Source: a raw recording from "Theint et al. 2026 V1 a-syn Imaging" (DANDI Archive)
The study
Lewy body dementias involve alpha-synuclein aggregates in cortical neurons and impaired visual perception. The authors inject primary visual cortex (V1) of Thy1-jRGECO1a mice with alpha-synuclein pre-formed fibrils, which seed aggregates, or a control solution, and image the awake, head-fixed mice through a cranial window over the following months.

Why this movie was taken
It is one of many sessions, with gratings or a black screen, collected to measure visually evoked and spontaneous activity. This one is 2 months after injection, in upper layers of V1; the file does not say which injection the mouse got. jRGECO1a brightens in neurons and their processes when they fire; aggregates are not reported. Left: fluorescence, fixed contrast. Right: same field, rise above each pixel's 30th percentile in this clip (dF/F, black 0%, white +69%), smoothed; faint flickering grain is photon noise. By protocol, gratings in one of 8 directions are shown to the opposite eye for 1 s, with 3 s gray between; onset times and directions are not in the file. Recorded at 10 Hz, 4 frames averaged (0.4 s per movie frame), 59.6 s excerpt of a longer recording; rigidly aligned, but motion in depth remains and bleaching is uncorrected. Pixels 1.1 µm. The excerpt was not chosen for its content and may be uneventful.

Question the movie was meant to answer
Which neurons or processes change in brightness during grating viewing, when, how often, and are the changes isolated or shared across the field?

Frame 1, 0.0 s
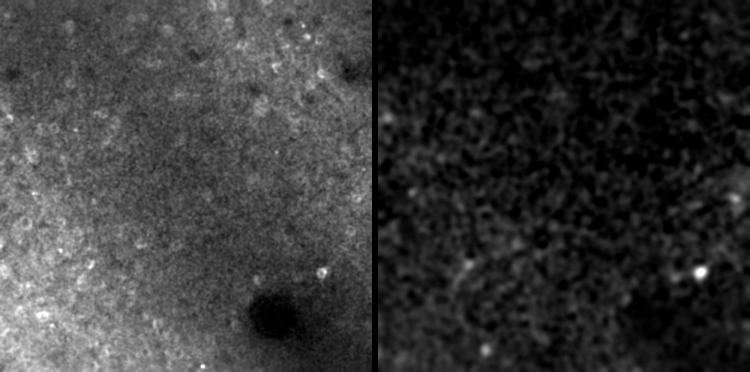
This is a sheet of upper-layer V1 in an awake mouse, where excitatory neurons pool thalamic and local cortical input and each tends to fire for a preferred grating direction. Action potentials open voltage-gated calcium channels, calcium binds jRGECO1a, and the cell brightens; once spiking stops the signal halves within about 0.11-0.18 s in published Thy1-jRGECO1a lines (PMC6181368), so even one 0.4 s frame can hold most of a decay. Many somata appear as rings because the sensor carries a nuclear export signal and is kept out of the nucleus; the haze between them is neuropil, the mesh of dendrites and axons. The large dark disc is probably a blood vessel descending through the cortex, and the broad dim band may be the shadow of vessels above. The experiment asks whether alpha-synuclein seeding alters how these neurons respond, though neither aggregates nor injection type can be read here.

At this moment activity is sparse, over a neuropil signal only slightly above its resting level. One neuron beside the vessel has roughly doubled its brightness, so it has probably just fired a burst. A few weaker spots are active elsewhere, including one with a thin tail, probably a small soma or dendritic swelling with calcium extending into its process. One frame cannot tell whether these signals are climbing or decaying, or whether a grating evoked them.

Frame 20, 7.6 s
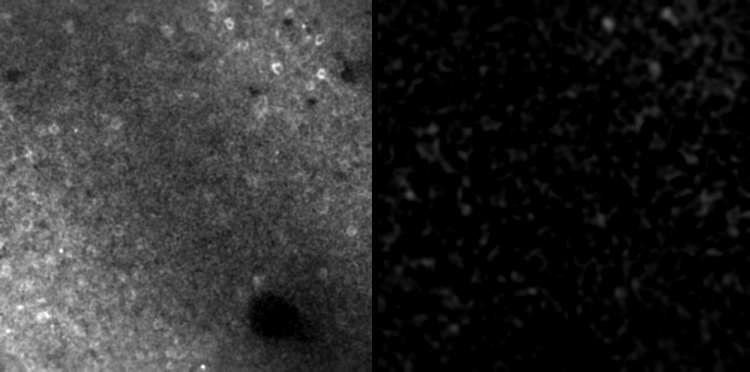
The network stays sparse, with different neurons firing brief bursts in turn. The neuron beside the vessel falls to about a third of its signal by 0.4 s and is near baseline by 1.2 s. It rises strongly again at 4.0 s, holds through 4.8 s and has lost most of that by 5.2 s. This second event starts almost alone, while the surrounding neuropil is at its dimmest, and lasts three frames, so a local burst is the likely cause. Elsewhere two somata in the brighter region flash at 0.8 s. At 6.4 s the active set changes: a compact spot in the quieter tissue far from the vessel flares for one frame, and a ring-shaped soma on the border of the brighter region lights up and stays bright through 6.8 s. By 7.6 s only weak signals remain, in a few somata of the cluster far from the vessel.

Neuropil also brightens across the field, peaking at 2.0 and again at 6.0 s, each time nearly a fifth above baseline. The same rings, dark gaps and vessel outline stay in place through both rises, so shared synaptic and axonal input fits better than motion in depth. The 4.0 s spacing matches the grating cycle, but two repeats without onset times cannot establish visual drive.

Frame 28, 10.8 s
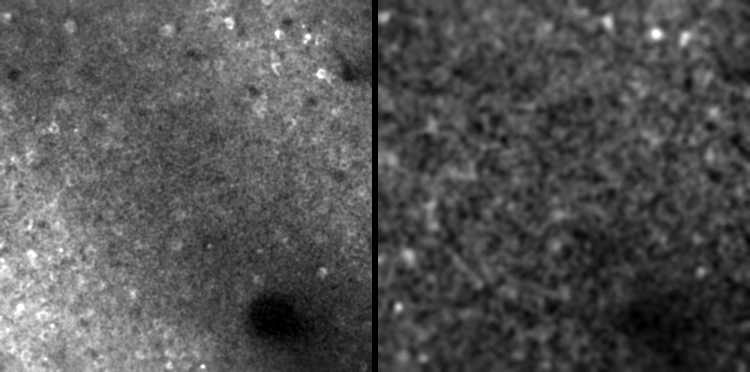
The network sinks to its quietest at 8.4 s, when one soma in the brighter region lights up almost alone, then the neuropil brightens mildly by 9.6 s and dims again by 10.0 to 10.4 s. By 10.8 s calcium signal rises across nearly the whole tissue within a single frame, to about a quarter above baseline. Two somata in the cluster far from the vessel, already active at 10.0 s, stand out above that rise, with a few others on the opposite side. The vessel gains less than a tenth of the signal that the tissue gains, so stray light from the screen is an unlikely cause. Synchronous input spreading through dendrites and axons, from a grating or from arousal, is plausible.

Motion in depth looks a weak alternative here, because the rings, dark gaps and tiny bright points keep their places as the signal jumps. A soma at the tissue edge brightens at 10.4 s and remains partly raised at 10.8 s, as calcium left by a burst would. The strong rise follows that of 6.0 s by 4.8 s, two frames later than the grating cycle would put it, while the weaker one at 9.6 s falls near the expected time.

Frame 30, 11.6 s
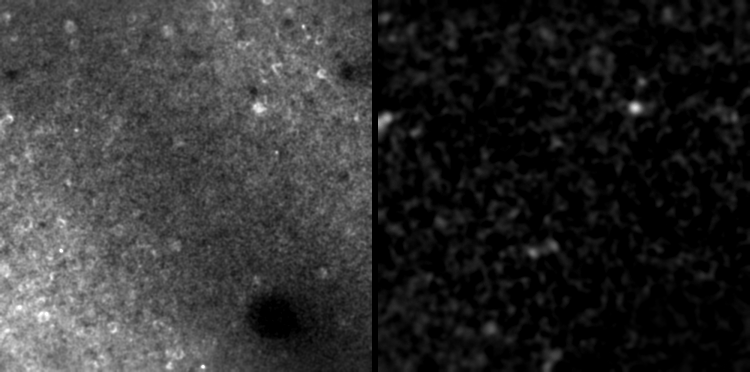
The shared rise collapses within 0.8 s while a different neuron becomes active: neuropil signal is already weaker at 11.2 s and close to baseline by 11.6 s. That pace suits the sensor, since jRGECO1a in Thy1 mice halves its signal in roughly 0.11-0.18 s after visually evoked activity (PMC6181368), so dendrites and axons clearing calcium after synchronous input explain the drop. A soma beside a small dark gap in the cluster far from the vessel, barely raised at 10.8 s, brightens at 11.2 s with short extensions that may be proximal dendrites, then stands out as a compact spot as its surroundings dim. Calcium entry during a local burst fits this.

The two somata that stood out at 10.8 s lose their signal by 11.2 s, which a short burst would do. Meanwhile a soma appears at the opposite edge of the tissue at 11.6 s. The tissue as a whole keeps its arrangement of cells, with at most a small drift in depth, so these exchanges read mainly as one group of neurons falling silent and another starting. Whether a grating drives the new cells remains unknown.

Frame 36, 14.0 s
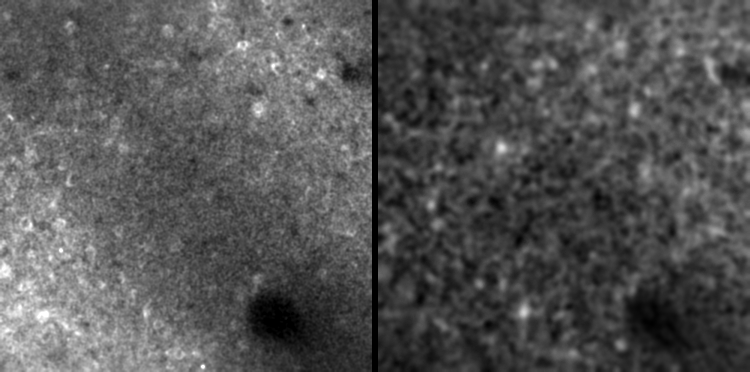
The neuropil passes through its quietest phase, then brightens again across the field: signal is lowest at 12.0 to 12.4 s, begins to recover at 12.8 s, is modestly raised at 13.2 and 13.6 s and jumps at 14.0 s to about a quarter above baseline while the vessel stays dark. A build-up over more than a second suits shared input recruiting dendrites and axons. The peak comes 3.2 s after that of 10.8 s, but the series 2.0, 6.0, 10.8 and 14.0 s stays within two frames of a 4 s cycle, as repeated gratings would produce with some jitter in the response.

The soma beside the small dark gap is quiet at 12.0 s, rises at 13.2 s, weakens at 13.6 s and is raised again at 14.0 s. The sensor is fast enough for these to be separate short bursts, though a small drift in depth around 12.4 s could contribute. The soma at the opposite edge stays raised to 12.4 s and returns at 13.2 to 13.6 s, so it too appears to fire repeatedly. A thin bright process beside the dark gap at the tissue edge appears with the 14.0 s rise, probably a dendrite or axon sharing in it. Other somata flash for single frames.

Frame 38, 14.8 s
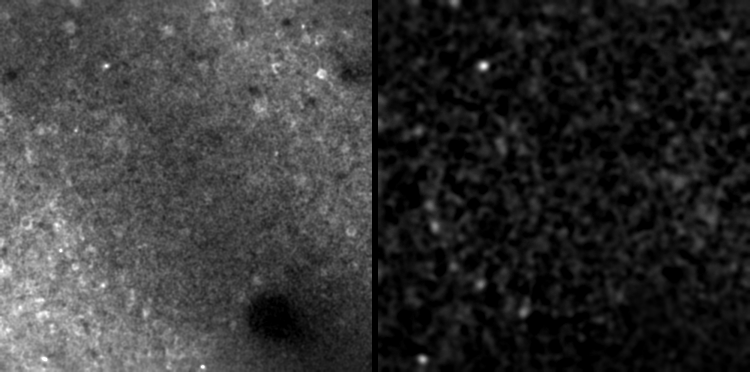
The shared neuropil rise ends as abruptly as it did after 10.8 s: the signal drops markedly by 14.4 s and is close to baseline across the tissue by 14.8 s. Dendrites and axons clearing calcium after synchronous input would do this, because the sensor loses half its signal in well under one frame. The rings and dark gaps keep their places, and the somata that were sharp at 14.0 s fade as ring-shaped outlines lose their calcium signal, so no large movement in depth is needed. The soma beside the small dark gap dims gradually over the same two frames, as a decaying transient would.

A compact spot in the quieter tissue far from the vessel, faint at 14.0 s, strengthens at 14.4 s and stands out at 14.8 s as the neuropil falls. It is the same spot that flared at 6.4 s, so a small cell or swelling that fires repeatedly is likelier than one drifting into view. A small process in the brighter region peaks at 14.4 s and is weaker by 14.8 s; it was also raised at 2.0 s, again during a shared rise. Both repeats fall near the shared rises, which makes visual drive more plausible, though onset times are unknown.

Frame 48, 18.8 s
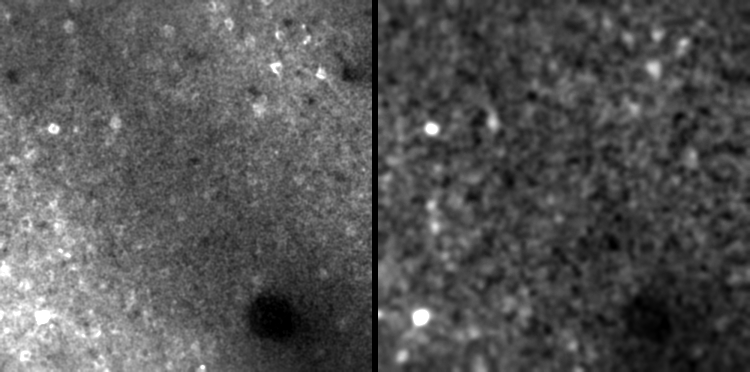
The tissue passes from its quietest state into another shared rise, with neurons active in both. Neuropil signal is lowest at 15.6 to 16.0 s, when the soma beside the vessel, the one active at 4.0 s, begins to brighten almost alone. It is strongest at 16.0 to 16.4 s, weaker by 16.8 s and gone by 17.6 s, a burst that again fills the gap between shared rises.

In the brighter region, one soma strengthens up to 17.6 s and is silent by 18.0 s, as a burst ending within that frame would be. Another soma there, visible in raw fluorescence throughout, is raised at 17.6 s, dips, and becomes very bright by 18.8 s. The ring-shaped soma on the border of the brighter region lights up at 18.4 s and stays bright at 18.8 s, when neuropil rises field-wide. It did the same at 6.4 s, 12 s earlier, so it behaves like a neuron answering some presentations and ignoring others.

The stronger shared rises (2.0, 6.0, 10.8, 14.0, 18.8 s) fall within two frames of a 4 s rhythm. The cells keep their places between quiet and active moments, so recurrent grating input to dendrites and axons is now the leading explanation, with arousal locked to the same cycle still possible.

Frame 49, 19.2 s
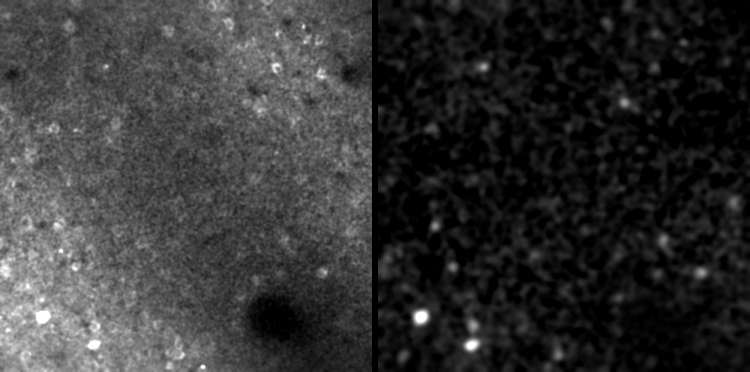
One neuron keeps its high calcium as the shared neuropil signal collapses, which strengthens the case for real firing. The soma in the brighter region that lit up by 18.8 s stays very bright in both raw fluorescence and dF/F. Because the sensor halves in under 0.2 s, a level held for another frame means the cell is still spiking or carries a very large calcium load.

Around it, neuropil falls close to baseline across the field within 0.4 s, and the border soma bright at 18.4 and 18.8 s fades to a faint ring. Both drops fit ordinary calcium clearance once input stops. Several somata in the cluster far from the vessel dim too, while their outlines stay where they were, so a shift of focus is not needed.

A second soma near the persistent one brightens abruptly as the neuropil falls, and the soma beside the vessel rises modestly, as it has before when the shared signal is low. These cells seem to follow the shared rise rather than join it. No link to a grating can be established from this pair of frames alone.

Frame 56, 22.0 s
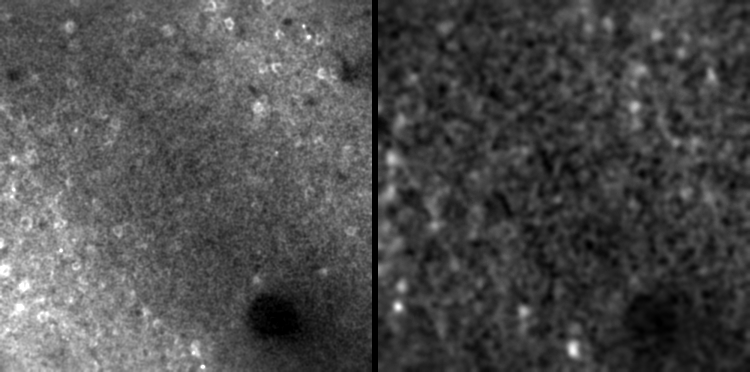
The network quietens, makes one small regional rise, then a few neurons brighten as another shared rise builds. The soma I took as firing at 19.2 s and its neighbour both lose about half or more of their signal by 19.6 s and are at baseline by 20.0 s, a decay well within the sensor's speed, so both were probably bursts. Neuropil rises modestly at 20.4 s, mostly in and around the brighter region, and falls again by 20.8 s.

At 20.8 s one soma in the brighter region stands out almost alone, the same cell that did so at 8.4 s. Two somata in the cluster far from the vessel follow at 21.2 s; one stays intense at 21.6 s and is much weaker by 22.0 s, a burst lasting about a second.

Neuropil builds from 21.2 to 22.0 s across the field while the vessel stays dark, as shared input would produce, and several somata at the tissue edge join it. The 22.0 s level falls on the 4 s cycle counted from 2.0 s, which supports repeated grating input, and the cells stay in register throughout.

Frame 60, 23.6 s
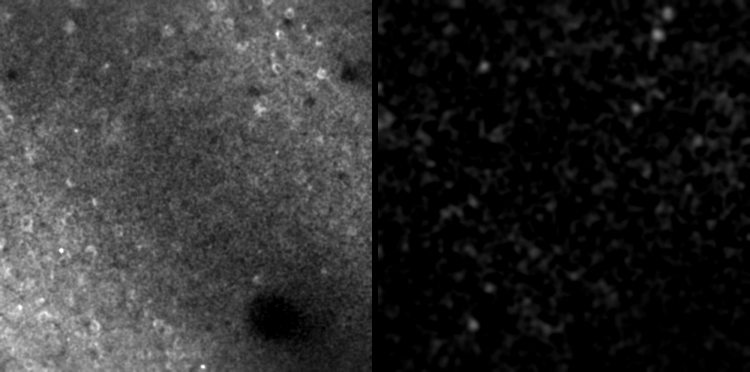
The network lets its shared rise subside in stages and falls to its quietest level of this stretch, with only scattered weak activity left. Neuropil signal peaked at 22.0 s. It drops by 22.4 s, recovers slightly at 23.2 s and is near or below baseline across the tissue by 23.6 s, so the input that drives it seems to come in an early strong part and a weaker later one.

In the brighter region, one small soma or process stays modestly raised from 22.0 to 22.8 s, outlasting the neuropil peak as continued spiking would. At 22.8 s the soma at the tissue edge flares and is still partly raised at 23.2 s; it is the cell that brightened at 10.4 s, so it is a neuron that fires repeatedly at a similar point after a shared rise. The soma beside the small dark gap stays active from 22.0 s and is strongest at 23.2 s, fading by 23.6 s. The compact spot in the quieter tissue, active at 6.4 and 14.8 s, flares at 23.2 s and halves by 23.6 s, a short transient. The view shifts slightly in depth around 23.2 s, too little to account for all of these.

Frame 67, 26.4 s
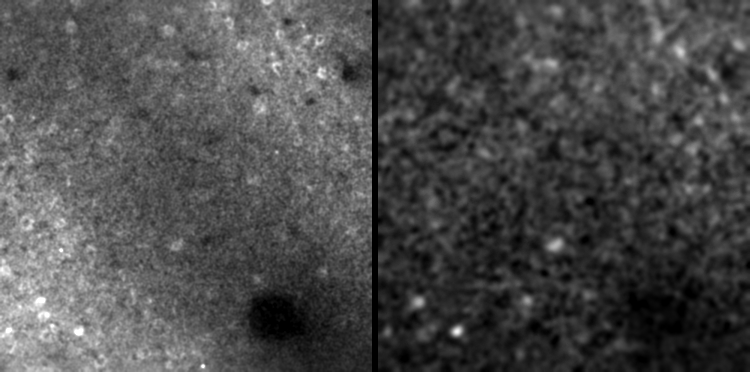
The network stays near silent for more than a second, then neurons and neuropil re-engage in two steps. Neuropil is lowest from 24.0 to 24.8 s. By 25.6 s it is modestly raised, with two bright somata in the brighter region; both lose most of their signal by 26.0 s, the course of a short burst. At 26.4 s neuropil brightens strongly, most in the cluster far from the vessel, and a different pair of somata lights up in the brighter region. A soma in the dim band, faintly active at 26.0 s, intensifies over the same step, plausibly real firing.

The 22.0 s peak and this rise both fall within a frame or so of a 4 s cycle counted from 2.0 s, so recurrent grating input becomes more plausible. Thin process-like streaks and a rim around a dark gap brighten at the tissue edge, as at 14.0 s. Their return with each strong rise suggests dendrites or axons taking part in it, since the cells around them do not move in or out of view.

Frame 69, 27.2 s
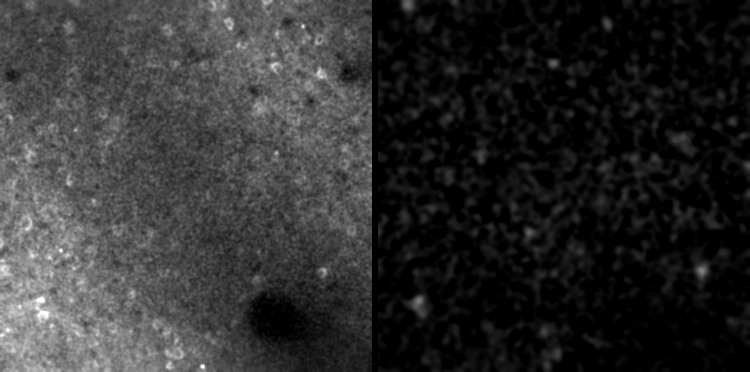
The network drops out of its shared rise in two steps while a few neurons hold their signal longer. Neuropil has dimmed but is still raised at 26.8 s, then falls to near baseline across the tissue by 27.2 s, as calcium clears after the input ends. In the brighter region, one soma of the 26.4 s pair stays raised throughout, as continued spiking would keep it, whereas its partner fades. The dim-band soma weakens at 26.8 s and is gone by 27.2 s, a graded decline compatible with firing. A compact spot bordering the cluster far from the vessel peaks at 26.8 s and persists weakly, plausibly a brief transient.

The soma near the vessel rises as the neuropil collapses, as it did at 4.0, 16.0 and 19.2 s. The rest of the field keeps its arrangement of cells, so refocusing is a poor explanation. This neuron appears to be active between shared rises rather than during them, perhaps because the input that drives the others suppresses it, or because it responds when that input ends.

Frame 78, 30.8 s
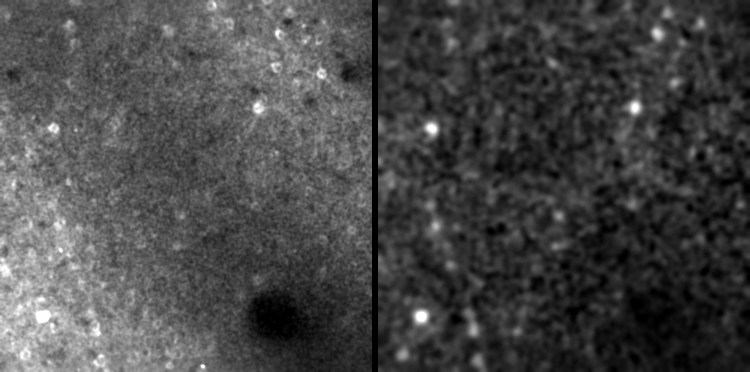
The network sinks to a quiet state, then re-engages in two steps, ending with several somata and the neuropil active together. The soma near the vessel peaks at 27.6 s, has about half that signal at 28.0 s and is silent by 28.4 s, when neuropil is close to baseline. Two somata in the brighter region flare at 28.8 s; one of them stays raised through 29.2 s and fades by 29.6 s, a burst lasting about a second. Neuropil is modestly raised at 29.6 and 30.0 s, slightly weaker at 30.4 s and higher across the field at 30.8 s.

Three neurons are the best candidates for driven firing. The border soma is bright at 30.4 and 30.8 s, 12 s after its response at 18.4 s and 24 s after that at 6.4 s. The soma in the brighter region that was so bright at 18.8 s, raised at 29.6 s, dips and again becomes very bright at 30.8 s, also 12 s later. The soma beside the small dark gap strengthens over the same two frames from ring to compact spot.

The 30.8 s rise lies within two frames of the 4 s cycle from 2.0 s. The repeated pairing of the same cells strengthens the grating interpretation: they may share a preferred orientation. Weak-then-strong rises, as near 10 and 26 s, could be onset and offset responses, but that is a guess.

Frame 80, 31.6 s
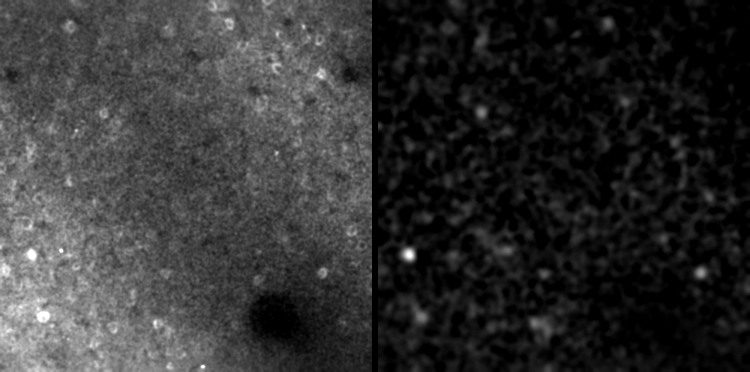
The network again loses most of its shared rise within one frame, while a few neurons hold calcium longer. Neuropil falls by more than half by 31.2 s and slightly further by 31.6 s, the speed expected of jRGECO1a once input stops. In the brighter region, the soma that became very bright at 30.8 s stays high at 31.2 s and is only weakly raised by 31.6 s. Its body remains in the raw image throughout, so this is one of the better cases for sustained firing followed by calcium clearance, and it repeats the course the same cell took at 18.8 to 19.6 s.

A second soma there becomes very bright at 31.2 and 31.6 s. It is the one that was raised at 28.8 s, so it was already in view and a new burst is likelier than refocusing. The soma near the vessel also rises as the neuropil collapses, the recurring alternation that suggests a cell active when the shared input is absent. The border soma loses most of its signal by 31.2 s, as a short response would. The soma beside the small dark gap dims more gradually, again fitting a transient that is ending.

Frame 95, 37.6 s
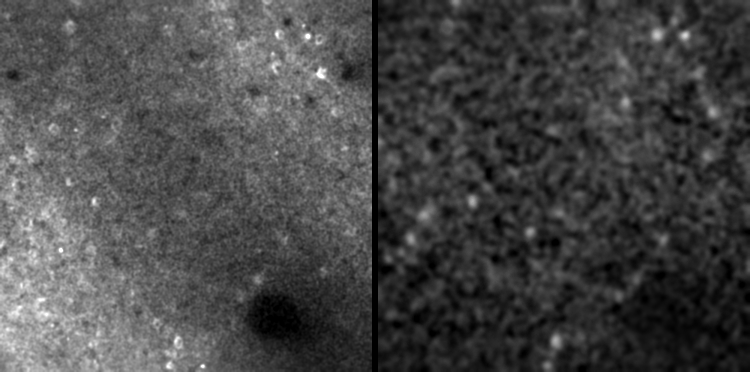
The network sinks deeper into quiet, makes one moderate shared rise, then begins a stronger one. Neuropil is lower at 33.2 to 33.6 s, jumps field-wide at 34.0 s, is already subsiding at 34.4 s, is nearly silent at 35.6 to 36.0 s and is clearly brighter at 37.6 s, mostly in the cluster far from the vessel, while the vessel stays dark. The 34.0 s peak falls on the 4 s cycle counted from 2.0 s, and the next is due at 38.0 s, so the 37.6 s level is probably its rising limb. Recurrent grating input gains support.

The soma near the vessel is weakly raised in the quiet phases (33.6, 36.0 s) and not when neuropil rises, keeping its opposite timing. The second soma bright at 31.6 s is silent by 32.0 s, a fast but ordinary end to a burst. The small process in the brighter region that was active at 14.0 to 15.2 s is raised again from 34.0 to 35.2 s, with the shared rise and beyond it.

One compact soma in the cluster far from the vessel is raised at both 37.2 and 37.6 s, a plausible response. Two compact spots at the tissue edge light up only at 37.6 s, so their origin is open.

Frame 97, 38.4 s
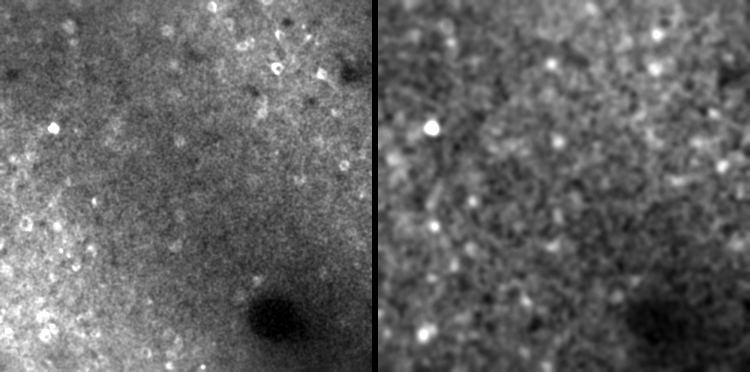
The network completes its strongest shared rise so far, and one neuron stands out as probably firing. Neuropil is already strongly raised by 38.0 s and reaches about 35% above baseline at 38.4 s across nearly the whole field while the vessel stays dark. Both levels fall within a frame of the 4 s cycle counted from 2.0 s, supporting repeated grating input to dendrites and axons.

The border soma, present in the raw image as a ring, rises at 38.0 s and then becomes by far the brightest cell. It answered at the same point of the cycle at 6.4, 18.4 and 30.4 s, and was silent or weak in most cycles between, as a neuron tuned to particular gratings would be. That repeat favours a burst of calcium entry over refocusing.

In the cluster far from the vessel, a soma visible only as a bright crescent becomes a full ring, and new rings emerge elsewhere. With the surrounding structure in place, this looks like calcium lighting up cytoplasm that is dim at rest. A small process beside the brighter region stays raised throughout, a steadier signal.

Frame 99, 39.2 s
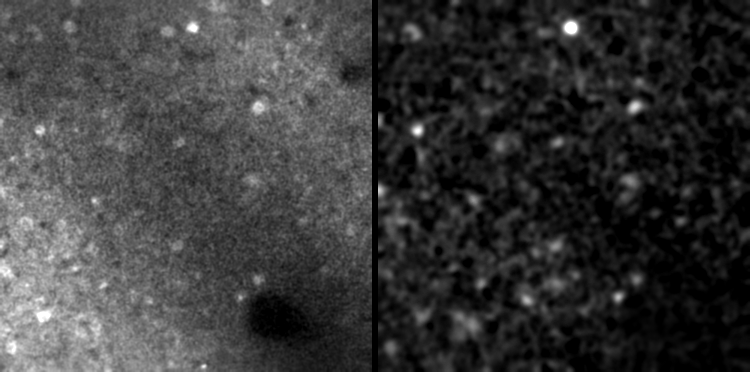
The network ends its shared rise in a graded step-down just as the tissue moves clearly in depth, so firing and movement now have to be separated. Neuropil was at its peak at 38.4 s, near the 4 s cycle; it is intermediate at 38.8 s and near baseline across most of the tissue by 39.2 s. Clearance after synchronous input explains that fall. At 38.8 s, however, the familiar crescents, compact somata and puncta of the cluster far from the vessel vanish from raw fluorescence together, and rings not seen before take their place. This is the first large change in which cells lie in the focal plane.

The border soma I favoured as firing at 38.4 s drops within 0.4 s and is gone by 39.2 s. Its decay cannot be judged because the plane has left it, so the firing reading rests on its rise and its earlier repeats.

In the quieter tissue toward the cluster, a soma emerges as a small ring at 38.8 s and becomes compact and very bright by 39.2 s against falling neuropil. It continues to brighten after the plane has already shifted, which favours a burst, though its first appearance owes something to refocusing. The soma beside the small dark gap again changes from ring to compact spot, equally ambiguous.

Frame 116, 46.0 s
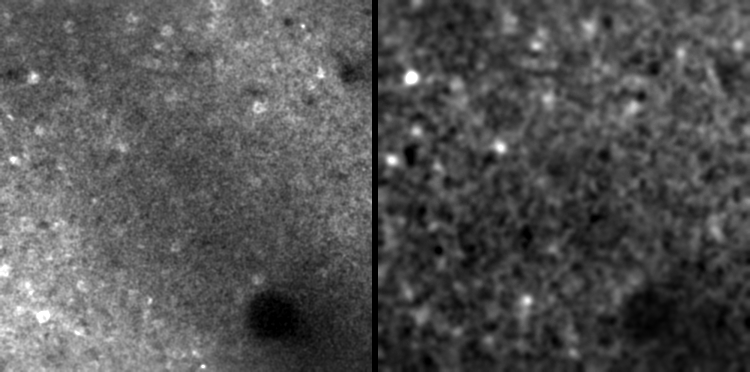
The network stays unusually quiet for about 5 s while the tissue lies at a displaced depth, so a partly different set of cells is being sampled. Neuropil is below baseline at 40.4 s and only faintly raised at 41.6 to 42.0 s, where the 4 s cycle would place a rise. One ring in the cluster far from the vessel stands out from 39.6 to 43.6 s, but it is bright throughout this stretch and was faint before it, so its apparent rise is mostly the new plane and not a transient.

A soma at the nearby tissue edge gives the better case for firing. It is raised at 43.2 s, climbs to about twice its contrast at this depth by 44.0 s, and declines from 44.4 to 45.2 s while neighbouring cells hold steady, a burst of roughly two seconds. The soma beside the small dark gap flashes at 44.4 s. The soma that was bright at 39.2 s fades in steps to 40.4 s, a course that fits calcium clearance as well as refocusing.

At 46.0 s neuropil rises field-wide on the 4 s cycle and several other somata light up, but the rings of the quiet period largely vanish, so the depth changes again. The weak response near 42 s could mean a less effective grating, a change of brain state, or simply different neuropil in view.

